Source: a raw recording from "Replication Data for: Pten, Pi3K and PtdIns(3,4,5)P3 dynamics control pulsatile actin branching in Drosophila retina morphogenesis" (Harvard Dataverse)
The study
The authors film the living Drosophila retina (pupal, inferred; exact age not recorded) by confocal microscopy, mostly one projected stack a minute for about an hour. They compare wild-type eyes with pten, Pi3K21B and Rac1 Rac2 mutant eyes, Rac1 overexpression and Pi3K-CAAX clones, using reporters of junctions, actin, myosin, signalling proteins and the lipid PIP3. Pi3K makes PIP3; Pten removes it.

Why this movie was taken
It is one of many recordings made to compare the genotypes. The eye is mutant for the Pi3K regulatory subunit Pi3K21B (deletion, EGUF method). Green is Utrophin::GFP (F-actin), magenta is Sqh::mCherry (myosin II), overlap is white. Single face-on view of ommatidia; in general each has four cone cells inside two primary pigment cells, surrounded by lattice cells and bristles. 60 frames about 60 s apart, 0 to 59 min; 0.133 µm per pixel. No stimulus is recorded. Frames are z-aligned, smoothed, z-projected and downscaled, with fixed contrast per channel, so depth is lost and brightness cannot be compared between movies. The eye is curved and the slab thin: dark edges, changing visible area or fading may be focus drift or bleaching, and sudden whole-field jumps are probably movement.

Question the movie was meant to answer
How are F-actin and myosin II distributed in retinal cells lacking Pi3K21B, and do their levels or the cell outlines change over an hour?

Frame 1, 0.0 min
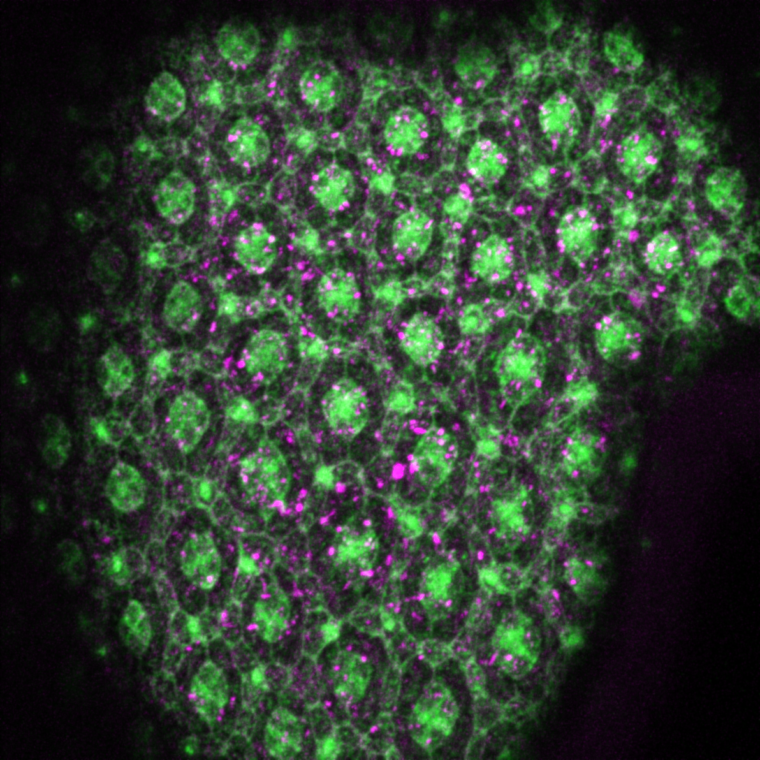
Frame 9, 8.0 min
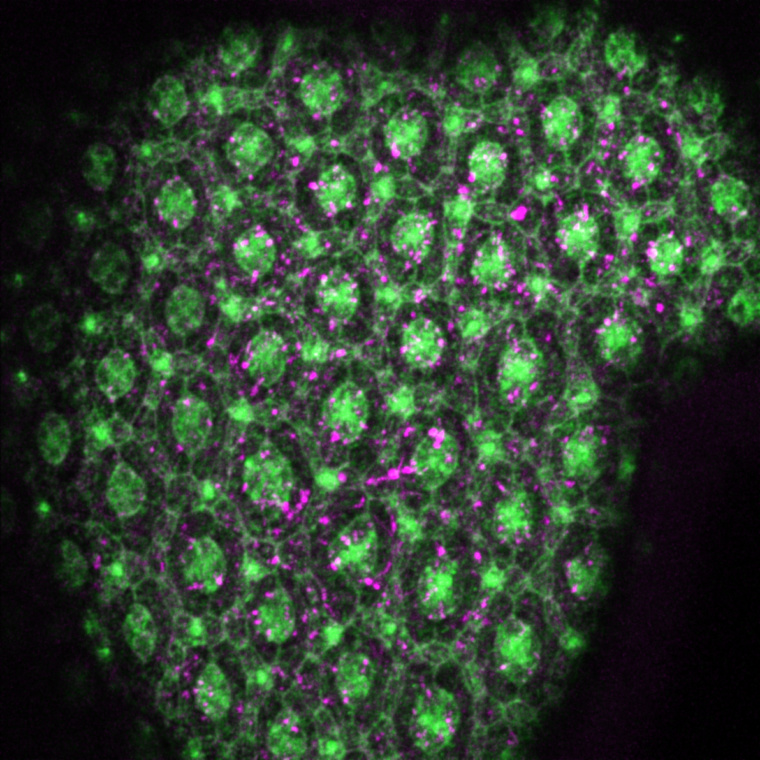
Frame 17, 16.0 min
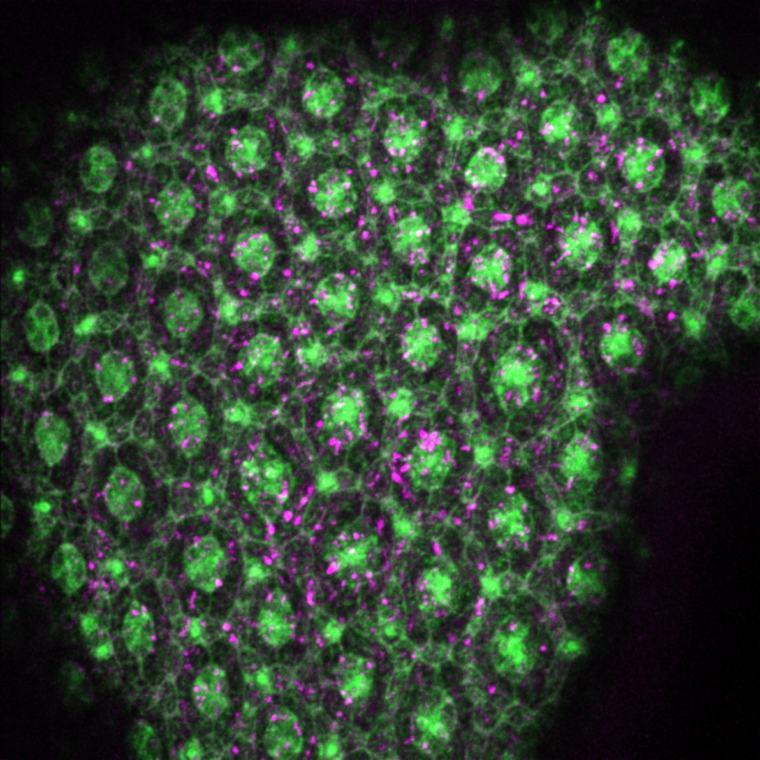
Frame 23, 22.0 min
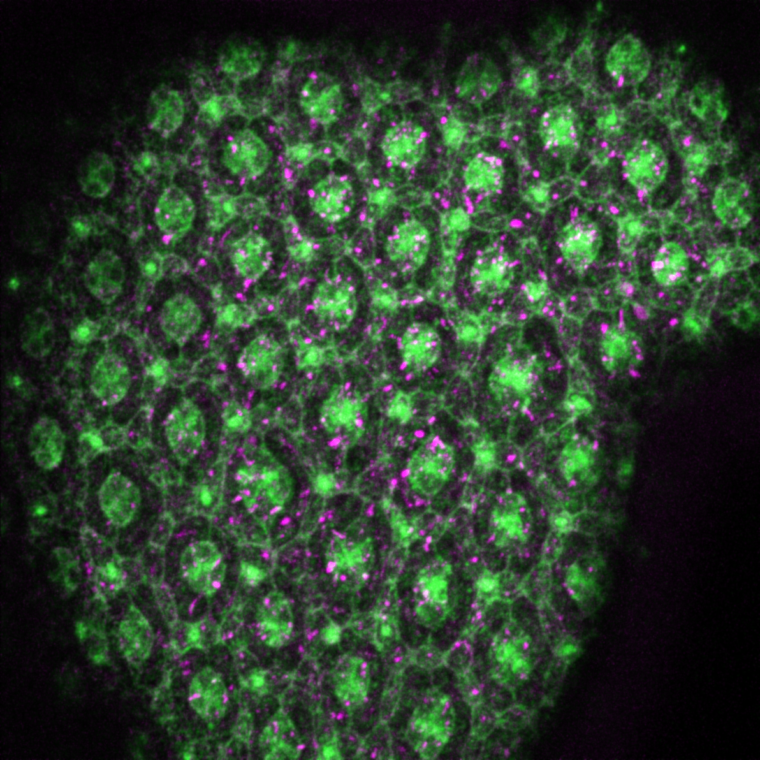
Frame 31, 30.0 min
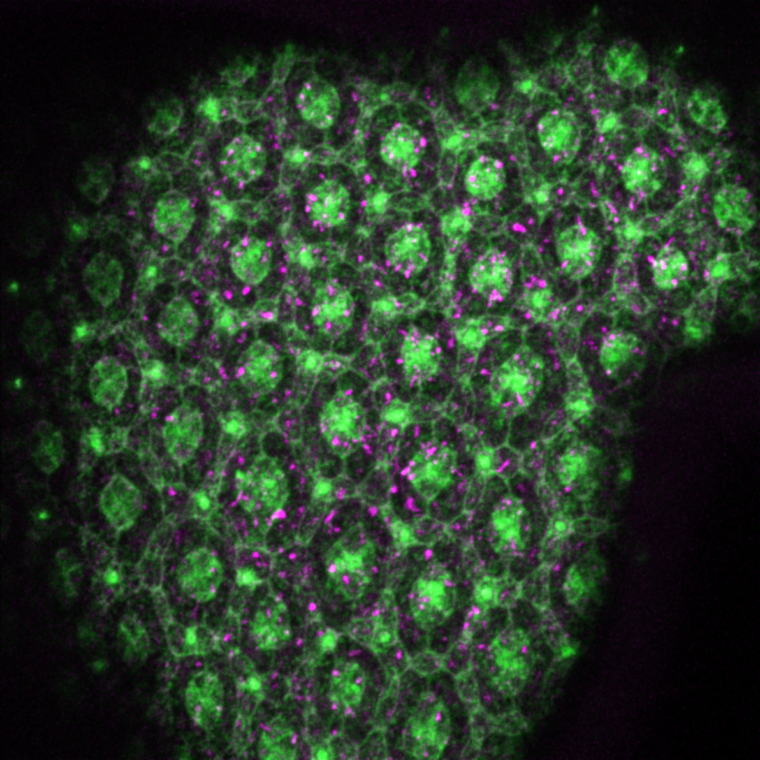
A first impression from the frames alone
Much of the brightest Sqh::mCherry sits in mobile bodies without matching F-actin, possibly engulfed debris or autolysosomes rather than working myosin. Seen: bright Sqh bodies move, cluster and scatter from minute to minute while Utrophin::GFP shows no matching structure and junctions keep their shape. Known: mCherry survives in acidic compartments; EGUF uses hid to kill eye cells that are not homozygous mutant; lowered class I Pi3K signalling promotes autophagy in other fly tissues. Inference: the bodies may be phagolysosomes holding remains of hid-killed cells, or autolysosomes increased by Pi3K21B loss. The first would be an effect of the method and the second of the genotype. The notes considered lysosomes but not these two origins. It also matters because whole-area Sqh measurements would partly report vesicles.

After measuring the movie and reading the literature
Bright myosin-reporter specks probably not working myosin
In one fly eye lacking a Pi3K subunit, the brightest specks of the red myosin reporter are small moving bodies with no matching actin signal; they may be compartments holding the durable red tag, but their nature and any link to the mutation or the cell-killing method are untested.

What cannot be tested comes first. The bodies' nature needs an acid or lysosome marker, or Sqh::GFP; their origin needs wild-type eyes with and without EGUF. No listed movie offers these. This is one eye.

What is seen: Sqh::mCherry shows a dim mesh, brighter on F-actin ridges than off them, and about 270 bright compact bodies per frame, median 0.7 um (crops). Linked bodies step about 0.4 um a minute and are elongated along their path, an alignment that falls to zero by 20-30 minutes. Most tracks are short, so I do not claim to follow individuals for long.

The bodies have no F-actin partner beyond chance. Of 2,318 larger-body detections, 560 sit on a green peak, against 563 and 533 at the same places 7 and 15 minutes later. Mean contrast is 152 in red and 1.4 in green; injected green at 5% of red was detected. This is an average and does not rule out partners at a few bodies. The bodies hold 6-9% of total red, and 20-28% of red above local background, so whole-area averages would be affected slightly.

Some measurements narrowed the picture. The cone-cell excess of 2.3-fold falls to 1.35 when the threshold follows local brightness. Load per ommatidium is stable (0.94 between halves; 0.93 after removing local brightness), but it also follows diffuse red (r 0.53), and only 1 of 40 ommatidia exceeds twice the mean. The apparent fall in number is fading. No green dip marks a vesicle interior.

Projection loses depth, so assigning bodies to cells is uncertain, and smoothing, saturation and display contrast exaggerate size and brightness. They would not make red bodies move without green.

My inference, about 50%, is endosomes or lysosomes retaining durable mCherry during ordinary turnover. The nearest paper opened reports red tags cleaved and accumulating in worm lysosomes (PMC10085801; also). Quenching of UtrGFP in acid means missing green cannot separate this from actin-poor myosin clusters (18%). More autophagy from Pi3K loss is possible but one lost input was insufficient in wing disc. Debris could come from hid or from normal Hid-dependent death, a source the first reader omitted; I made no systematic search for dying cells.

The source, Malin, Rosa-Birriel and Hatini, Dev Cell 2024, could not be opened. The observation is confirmed, its proposed origins are untested, and its value is as a caution about a reporter.

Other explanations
1. Myosin clusters or aggregates not in vesicles, about 18%. For: Sqh is the tagged protein; medial actomyosin pulses are known here (PMC12848579); short tracks would suit short-lived clusters. Against: no F-actin partner beyond chance, 560 against 563 of 2,318, and elongation along movement. Actin-poor clusters are not excluded.
2. Autolysosomes increased by Pi3K21B loss, about 10%. For: Pi3K restrains autophagy. Against: in wing disc autophagy appeared only when both InR and Stitcher were compromised. No increase can be shown without wild type.
3. Remains of engulfed cells, from hid in EGUF or from normal, Hid-dependent pupal death, about 10%. For: stable uneven load, though only 1 of 40 ommatidia exceeds twice the mean. Against: small size. No dying cell was noticed in the frames viewed, but no systematic search or death marker was used. The first reader omitted normal death.
4. Autofluorescent granules, bleed or noise, about 7%. Against bleed: no green partner. Against noise: mutual links within 0.8 um 60% at 1 min, 8% at 50 min. An unlabelled eye is needed for autofluorescence.
5. Other or mixed, about 5%.

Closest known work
Nearest opened: PMC10085801 (by passages): red tags can be cleaved and accumulate in lysosomes while green ones are quenched. Same: proposed reporter behaviour. Differs: C. elegans, lysosomal/secreted fusions. What is left as new is only a description, in one Pi3K21B eye, of Sqh::mCherry bodies lacking F-actin; their lysosomal nature is not shown.
PMC3931630 (abstract passages): mCherry released from NPC2, a lysosomal fusion.
PMC5022056 (by passages): Sqh::GFP at outer interfaces of primary and cone cells; returned passages mention no puncta, which is not a test. Differs: GFP, mosaics.
PMC12848579 (by passages): Sqh::GFP on actin fibres at 40 h; summarises medial actomyosin pulses.
PMC3720245 (by passages): InR/Stitcher/Pi3K suppress autophagy in wing disc.
PMC1950886 (by passages): Hid-dependent normal interommatidial death.
PMC10737437, PMC8908789 and PMC5856465 not available.

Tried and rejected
- Displaced green partner: raw offset peak 3.8 vanishes against a time-shifted control (maximum 0.9).
- Insensitive green test: rejected by injection.
- Drift as movement: shifts 1 px or less.
- Alignment as a linking artefact: falls to zero by 20-30 min.
- Decline in number, 291 to 223: vanishes with fading-scaled threshold.
- Strong cone-cell enrichment: withdrawn, 2.3 falls to 1.35.
- Dark holes in green: none.
- A check gave no output, rerun as a check. Final EGUF search refused.
- Could processing produce it? Projection can place bodies at other depths over cells and hides true depth, so cell assignment, and overlap with green, are uncertain. Smoothing sets the minimum apparent size, and saturation and fixed contrast exaggerate the bodies. Neither makes one channel's bodies move without the other. One-minute sampling limits tracking.

